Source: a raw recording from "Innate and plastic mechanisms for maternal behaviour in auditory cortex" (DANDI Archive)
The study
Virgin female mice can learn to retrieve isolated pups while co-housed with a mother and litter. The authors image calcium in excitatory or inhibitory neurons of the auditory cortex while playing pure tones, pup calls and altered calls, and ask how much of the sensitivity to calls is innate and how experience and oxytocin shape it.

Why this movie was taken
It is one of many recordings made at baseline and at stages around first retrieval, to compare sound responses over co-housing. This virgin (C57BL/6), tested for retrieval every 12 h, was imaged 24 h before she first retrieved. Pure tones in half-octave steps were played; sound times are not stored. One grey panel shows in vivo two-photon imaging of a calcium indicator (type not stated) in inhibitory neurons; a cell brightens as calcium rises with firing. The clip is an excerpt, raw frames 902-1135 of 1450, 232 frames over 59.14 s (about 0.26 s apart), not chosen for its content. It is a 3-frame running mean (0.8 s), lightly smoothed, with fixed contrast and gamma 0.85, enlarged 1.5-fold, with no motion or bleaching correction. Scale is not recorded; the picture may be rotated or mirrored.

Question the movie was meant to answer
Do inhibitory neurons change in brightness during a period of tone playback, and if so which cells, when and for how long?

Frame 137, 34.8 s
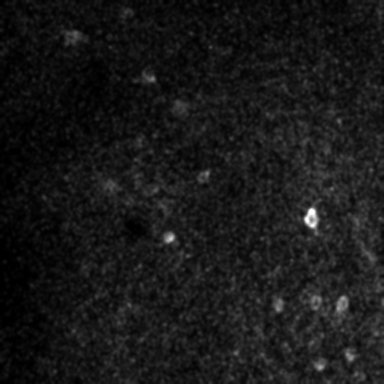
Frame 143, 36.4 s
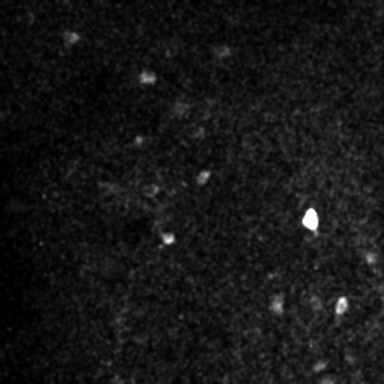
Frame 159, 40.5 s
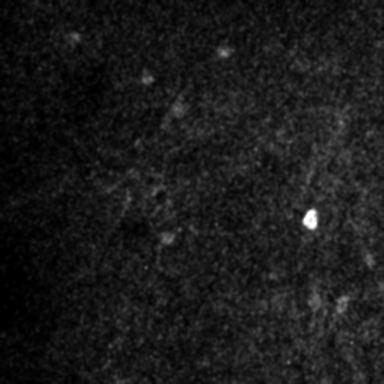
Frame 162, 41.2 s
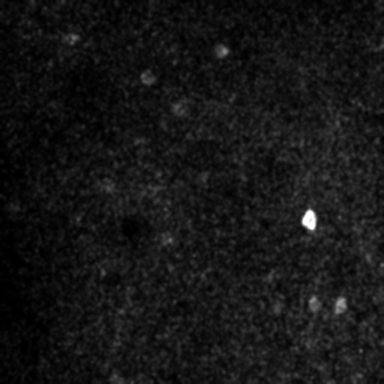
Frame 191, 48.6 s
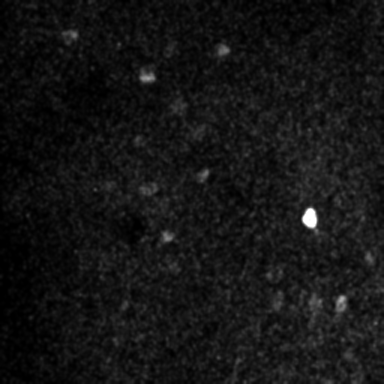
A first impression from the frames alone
One distant interneuron rises late and outlasts the group in two successive bouts. Seen: this soma is almost absent at 35.3 s when most others rise, returns at 36.4 s, climbs over several seconds, is bright at 42.2 s and still clear at 43.8 s after the brightest cell has fallen to a dim ring. In the second bout it is bright from 48.6 to 52.2 s and still clear at 54.0 s as the brightest cell dims. Inference: this may be a cell driven slowly by neuromodulation or by facilitating recurrent input, or released from inhibition when the early cells stop. Slow depth drift that brings it into the plane late is the rival, though two similar courses make chance less likely.

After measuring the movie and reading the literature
One inhibitory neuron peaks late in two bouts
In a mouse's auditory cortex, one inhibitory neuron peaked seconds after most of its neighbours in two of five bouts of shared activity, one of them disturbed by tissue movement, but did not lag in the other three or clearly in another recording of the same spot.

The tests that would decide the cause cannot be run: tone times, depth stack, full recording and cell type are missing. Of those that could be run, two went against the claim. The lag does not repeat significantly in the one other movie holding this cell, and it loses significance when the period of tissue displacement is dropped and motion is modelled.

What is seen is a real brightness change in one inhibitory neuron. In a minute of tone playback the imaged cells brighten together in bouts. In the long bout near 36 s this cell peaks at 42.5 s, after all 8 other active cells; in the next it peaks at 51.5 s, more than a second after 6 of 8. Cells M and I were also late in that second bout, and both rose later than this cell. In the remaining three complete bouts none of the 8 peaks more than a second before it. So it is late in 2 of 5.

It also ends after the others in both bouts, but only 0.5 and 1.3 s after the brightest cell, which is clipped on the display.

Over the whole clip, a leaky sum of the group's activity fits the cell much better than the activity itself, even after allowing for choosing the best of nine cells (p = 0.03). Much of that rests on the first long bout. The field jumps at 30.5 s and settles slowly while the cell climbs. Nearby cells had recovered by 35.5 s, which argues against depth shift as the whole account but does not exclude it. The 3-frame averaging cannot produce a delay of seconds.

The likeliest reading is ordinary: the cell joins shared bouts and has later events of its own, perhaps to later tones, with movement deepening its absence beforehand. Its climb in the first bout is stepped, and 7 of 9 events halve within 1.3 s, though two take 2.8 and 4.6 s, so slow dynamics are not ruled out. Neuromodulation, facilitation and disinhibition are untested.

The source paper could not be opened. The nearest paper opened reports somatostatin interneurons peaking later than parvalbumin cells and persisting in pre-ictal activity (PMC6462485); facilitating inputs offer a mechanism on far shorter times (PMC10601374). What remains new is one unrepeated example in one cell of one mouse, and nothing wider should be claimed.

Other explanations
1) Depth shift as the main cause of the bout-2 delay: about 30%. FOR: a shift of up to 3.4 px starts at 30.5 s, dims A, B, C and steady cell D near 31.5 s, and recovers slowly as A climbs; bout 3 starts during a 2 px vertical shift. The lag loses significance once the displaced window is dropped and motion is modelled. AGAINST: C, D and E are at normal or raised levels by 35.5 s; the gain survives motion terms when all frames are kept (corrected p = 0.01), though in-plane terms cannot measure depth; a model fitted before 31 s predicts A with negative correlation, -0.27 to -0.30, but it fails for most cells.
2) Slow neuromodulation or leaky integration (tau 2-6 s): about 8%. FOR: best fit over the clip. AGAINST: no lag in 3 of 5 bouts; not repeated in the second session.
3) Release from inhibition when early cells stop: about 5%. AGAINST: in bout 2 A is already at 505 units at 36.9 s while the others are near peak, and it ends with or soon after B. No excitatory cells are imaged, so it is not tested directly.
4) Chance timing of one chosen cell with no special cause: about 2%; it overlaps with independent events.
5) Display clipping explains much of the impression that A outlasts B, not A's late peak, since A is unsaturated.

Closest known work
Nearest opened: PMC6462485 (passages). Parvalbumin interneurons peak early, somatostatin interneurons significantly later and persist, in induced pre-ictal activity; it cites the same order under physiological drive. Same: some interneurons peak later and last longer. Differs: epileptiform activity and typed populations. What is left as new here is one untyped auditory cortical cell with a 3-7 s late peak in two bouts, unrepeated.
PMC10601374 (passages opened): facilitating inputs delay recruitment of somatostatin cells in barrel cortex; a candidate mechanism, at tens to hundreds of milliseconds.
PMC9279161 (passages opened): brain-state modulation differs among visual cortex interneurons; no comparable lag in the passages seen.
PMC8387235 (passages opened): same co-housing behaviour; auditory cortex photometry, no inhibitory-cell lag in the passages seen.
PMC4960236 (abstract only, search title): somatostatin and VIP cells in Up states. PMC4978722 (abstract only): sustained activity in rat auditory cortex, not interneuron specific.

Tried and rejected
Registered traces of 14 cells with saturation check; per-bout lags and motion regression; halo around B as an unsaturated proxy, only r 0.64 with B, not relied on; leaky-integrator and delay models and event decays; screen of six movies, whose second flag of A in NV47 proved not significant; selection-corrected circular-shift test with motion terms and excluded windows, region-size and re-tracking checks; per-bout timing in the second NV47 movie. A fixed delay is rejected by the three unlagged bouts. Slow indicator kinetics alone are unlikely because 7 of 9 events halve within 1.3 s, but two do not.
PROCESSING: the centred 3-frame mean does not shift timing (0.0 s) and spans 0.8 s, too short to create a 3-7 s delay. Single-plane imaging without depth correction could contribute. Fixed contrast clips B. The excerpt cuts off the first bout and leaves five complete ones; it is 232 of 1450 frames, so consistency over the recording is untested.

